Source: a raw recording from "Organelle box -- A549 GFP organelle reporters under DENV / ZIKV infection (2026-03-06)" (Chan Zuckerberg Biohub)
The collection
Live A549 human lung adenocarcinoma cells, each well carrying one GFP-tagged organelle marker, were imaged in 3D every 6 hours on a spinning-disk confocal. Wells were infected with Dengue virus, infected with Zika virus, or left uninfected (two replicate wells), so that organelles and cell shape can be compared between conditions. Nobody chose this recording for what it shows, so it may be uneventful.
This movie: one field of uninfected control well B1. Left, GFP-tagged MAP4, a marker for microtubules, as a maximum projection that may not span the cells' whole depth. Right, label-free phase of the same field, one plane, reconstructed from brightfield. 0.353 µm per pixel. There are only 4 frames, at 0, 6, 12 and 18 h after the first frame; cells can move, divide or detach unseen between them. Fluorescence is reduced in size and shown at fixed contrast with gamma 0.7, so the brightest parts can saturate. Bleaching, drift and focus are not corrected. No virus was added to this well, and there is no separate nuclear, membrane or infection channel. Fields of one well may overlap and are not independent replicates.

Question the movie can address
In uninfected cells, what do the MAP4 signal, cell shape, cell position and cell number look like across the 18 h, and what, if anything, changes?

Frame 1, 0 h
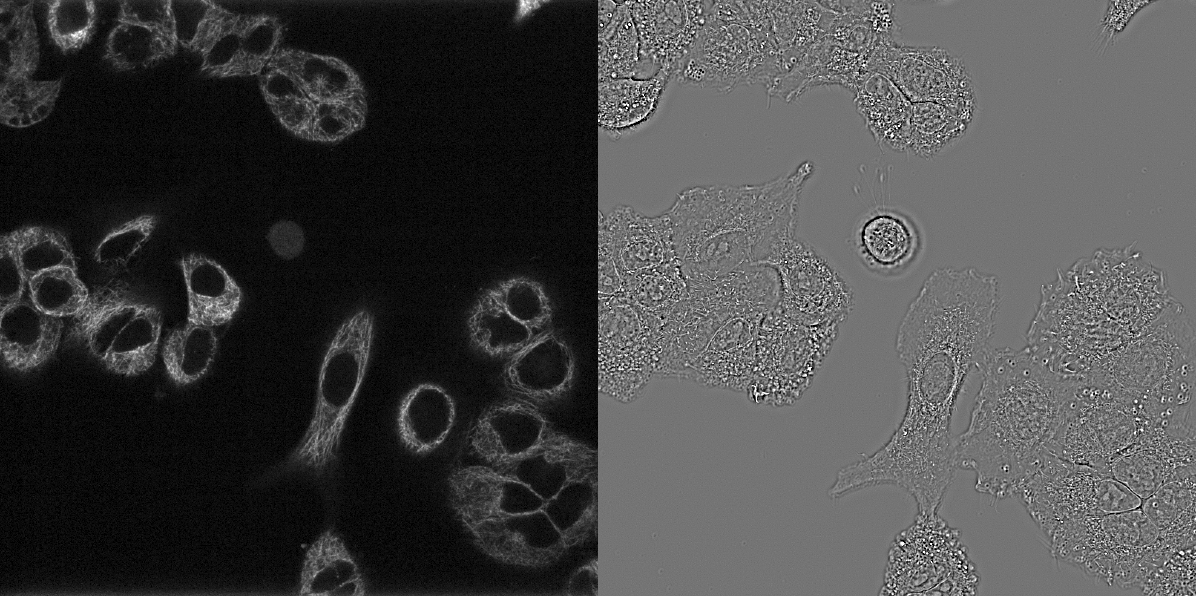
These A549 cells are epithelial, and each builds a microtubule network that positions organelles, carries vesicles and supports cell shape, then is rebuilt into a spindle at mitosis. MAP4 binds along the microtubule sides and, from other work, stabilises them until mitotic phosphorylation weakens its grip (PMC12830715). GFP-MAP4 therefore reports polymer plus any unbound protein, not microtubule growth. With no virus added, this well sets the baseline of migration, division and death against which Dengue or Zika effects can be judged.

Most cells are in interphase: MAP4-decorated filaments form cages around nuclei that exclude the marker, and no spindle is evident. The cells sit in cohesive islands with open substrate between them. At an island's edge, one elongated cell has microtubules running along its long axis, as expected of a polarised, possibly migrating cell. Phase shows that it and its neighbours spread well beyond their MAP4 signal; the projection probably misses much of the thin basal cytoplasm, so the MAP4 outline understates cell area.

One isolated cell is round and refractile, with fine fibres on the substrate beside it. Its weak MAP4 signal is even from centre to edge, with no filaments, no spindle and no dark nucleus. An intact interphase nucleus should leave a void, so this cell has probably lost its nuclear barrier, either because it is dying or because it is in mitosis with its spindle absent or outside the imaged depth.

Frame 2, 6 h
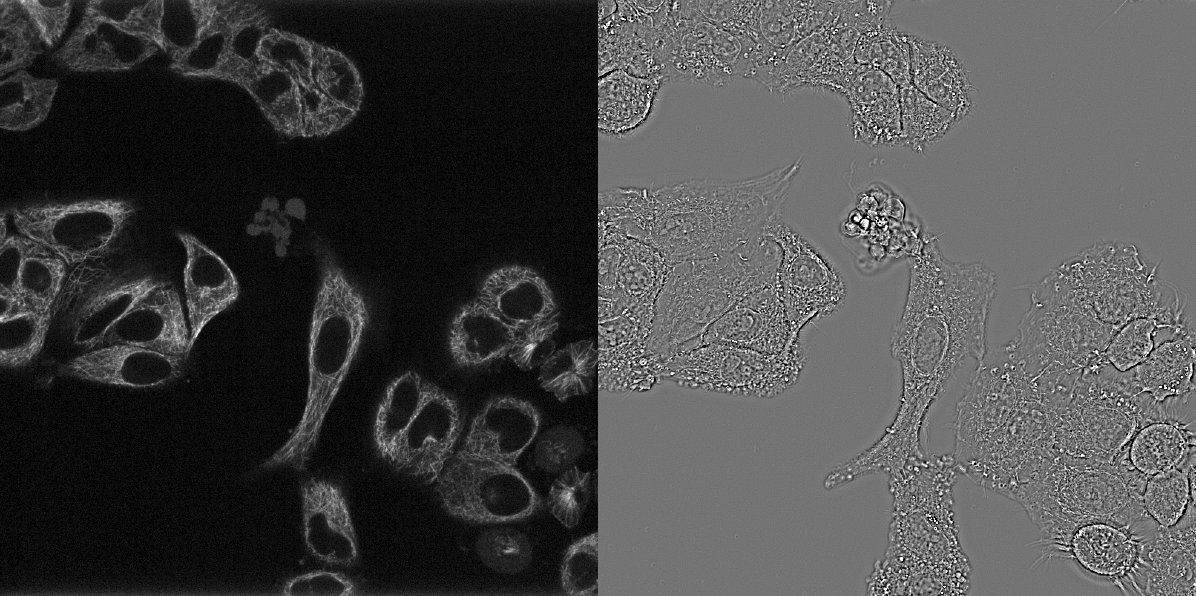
The island that was wholly interphase at 0 h now holds dividing cells. Two have rounded up, and retraction fibres still tether them to the substrate. Their MAP4 signal is weak and even except for a brighter central structure, probably a spindle; this fits interphase microtubules being dismantled as mitotic phosphorylation loosens MAP4. Nearby, three small smooth-edged cells contain bright radiating microtubule bundles, probably recent daughters rebuilding their networks. At the island's near edge two interphase nuclei lie where a single one sat at 0 h, which suggests a division already completed, though none was caught.

The isolated round cell has broken into a cluster of filament-free bodies, as in apoptosis. This shows that it died, but not from which stage: cells held in mitosis can also die by apoptosis (PMC5278668). Division and death therefore both occur without virus.

The elongated cell keeps its axis, with a narrower tail of bundled microtubules and its opposite end now touching the dying cell. Its nucleus has moved about 10 µm that way, half its own length, suggesting slow migration. The neighbouring island's cells have reshaped and rearranged. Their MAP4 networks look wider while phase outlines changed little, so part of this may reflect imaged depth.

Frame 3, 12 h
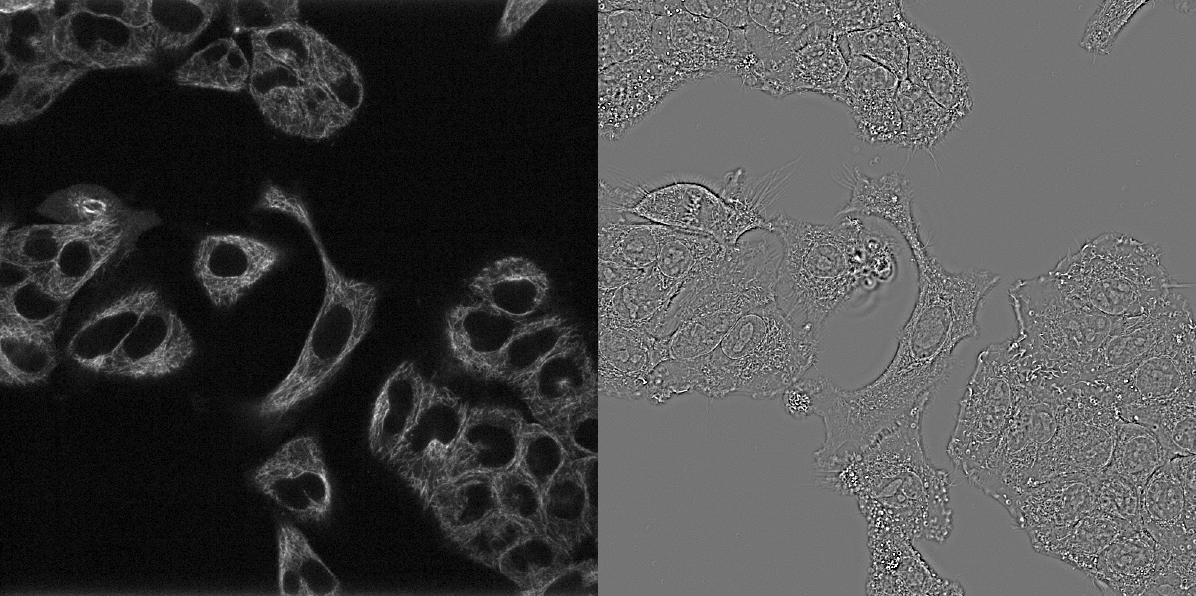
The island that held the rounded cells has returned to interphase. Its two mitotic cells and the small cells with radiating bundles are gone, replaced by closely packed cells with filamentous MAP4 cages around small nuclei. The rounded cells have probably divided and their daughters respread, though cells entering from outside the field could add to the count.

Mitosis has now begun in the opposite island, where a widely spread edge cell lay at 6 h. A domed cell there has weak, diffuse MAP4 around a bright oval spindle, and phase shows a dense bar across the spindle's middle, as expected of chromosomes aligned at metaphase. Retraction fibres fan out where the edge cell's arm had been, so this is probably the same cell rounding up. Division is therefore continuing but not synchronised across islands.

The apoptotic remnant has lost nearly all its MAP4 signal and now lies against a neighbouring cell; engulfment is possible but cannot be told from sticking.

The elongated cell has extended a thin, microtubule-filled arm ending in a spread fan, while its other end has broadened too. Its nucleus has advanced only about 4 µm further in the same direction, so this interval is mostly stretching and reshaping over slow migration.

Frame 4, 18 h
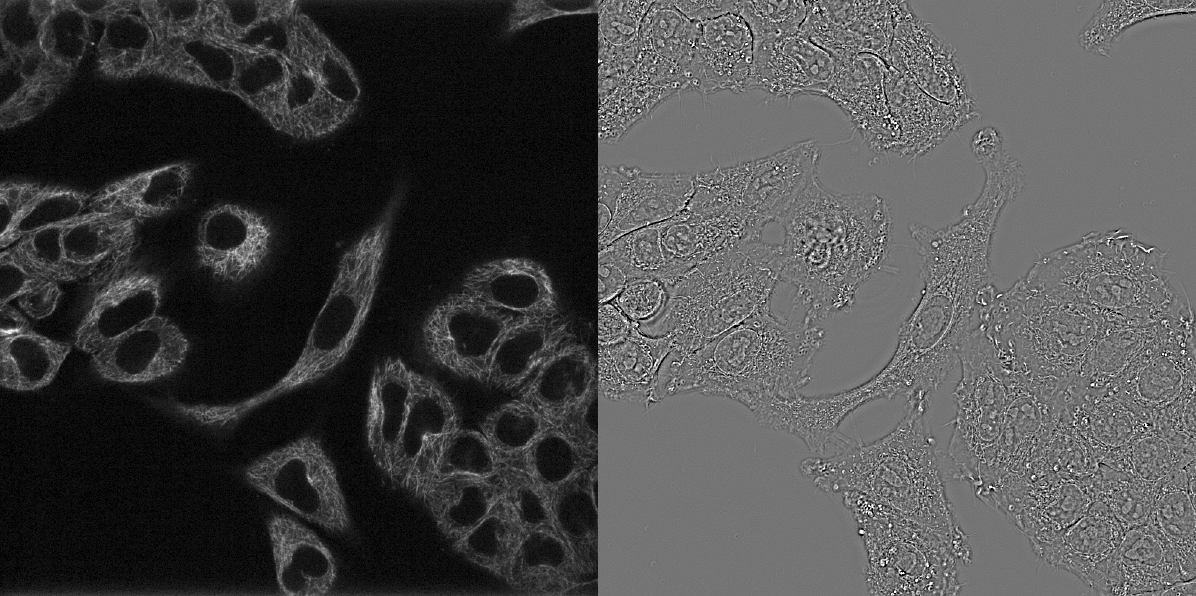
The last mitosis seen has evidently ended: the domed cell and its metaphase spindle are gone. Two interphase cells now lie end to end along that edge, separated by a cleft and each filled with MAP4-decorated filaments. They are the likely daughters, though the division itself was not caught. Two small, rounded, sharp-edged neighbours in the same island, one with a compact filament cage, may be products of another recent division. No clear spindle remains.

The elongated cell is stretched at both ends. Its lower end has become a long microtubule-filled tail that reaches the opposite island. Its upper end now points another way: phase shows an arm with a rounded tip at least as long as the last one, where MAP4 fades out, probably because the thin cytoplasm leaves the imaged depth. The earlier fan has been withdrawn or swung across. The nucleus advanced about 4 µm more in the same direction, so protrusion and retraction accompany slow net migration, about 17 µm in 18 h.

The cell beside the apoptotic remnant now carries refractile bodies over its central region, with its MAP4 network skewed to one side. MAP4 filaments run without a gap where the clearest body beside the nucleus lies, and a large phagosome should exclude them. Engulfment is therefore not shown; bodies lying on top fit as well.

Across 18 h, these uninfected cells divide, reshape and lose at least one neighbour, while interphase MAP4 networks stay filamentous.

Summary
Each A549 cell keeps a MAP4-decorated microtubule network around its nucleus during interphase, takes it down to build a spindle at mitosis, and rebuilds it afterwards. At 0 h nearly all cells are in interphase, with filament cages in cohesive islands; one round cell lacks filaments and any nuclear void. By 6 h two cells in one island have rounded up with weak, diffuse MAP4 and probable spindles, three small neighbours hold radiating bundles, and the round cell has fragmented as in apoptosis. By 12 h that island is back in interphase and more crowded, while a cell in the opposite island is in metaphase, with a bar of aligned chromosomes across its spindle. By 18 h two interphase cells lie in its place, and the apoptotic bodies appear to lie on or in a neighbour. The elongated cell repeatedly extends and withdraws its ends while its nucleus migrates slowly one way: about 10 µm in the first 6 h, then about 4 µm in each later interval.

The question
Partly answered. Interphase MAP4 stays filamentous and perinuclear in all four frames, with no evident progressive collapse; the loss of filaments is confined to rounded mitotic cells (6 and 12 h) and the dying cell (0 and 6 h). Islands keep their positions but spread, so that cells cover about 50% of the field at 0 h and 62% at 18 h in phase; cells within them rearrange and edge cells change shape most. In the island that held mitoses at 6 h, nuclei rise from about 10 at 0 h to about 15 at 12 and 18 h, consistent with proliferation. Exact counts and division rates are not available: cells cross the field edge, the projection misses thin cytoplasm, and no division was caught from start to finish. One field with uncorrected bleaching and focus cannot support intensity comparisons or represent all uninfected wells.

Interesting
1. A neighbour may have engulfed the apoptotic cell. Bodies touch its edge at 12 h and overlie its centre at 18 h, with microtubules skewed to one side. Epithelial cells can clear corpses (PMC5712531), but MAP4 filaments show no gap at the clearest body beside the nucleus, so the bodies may simply lie on top. Confidence is low; z-stacks with membrane and acidification dyes, imaged every few minutes, would test it.

2. Some nuclei are deeply notched, with MAP4 bright in some notches. Notched nuclei are present from 0 h, and one with a bright focus at 6 h keeps its notch to 18 h; other uninfected fields show them too. The microtubule-organising centre may sit there and indent the nucleus, or these may be lobed or paired nuclei. The notch is fairly certain, its cause is not; pericentrin and DNA labelling, plus brief nocodazole, would separate these.

3. At 6 h, small cells with radiating bundles cluster with mitotic cells. They may be daughters rebuilding microtubules, and their grouping may reflect related cells with similar cycle timing. Confidence is moderate for daughters, low for shared timing; lineage tracking with a cell-cycle reporter would test both.

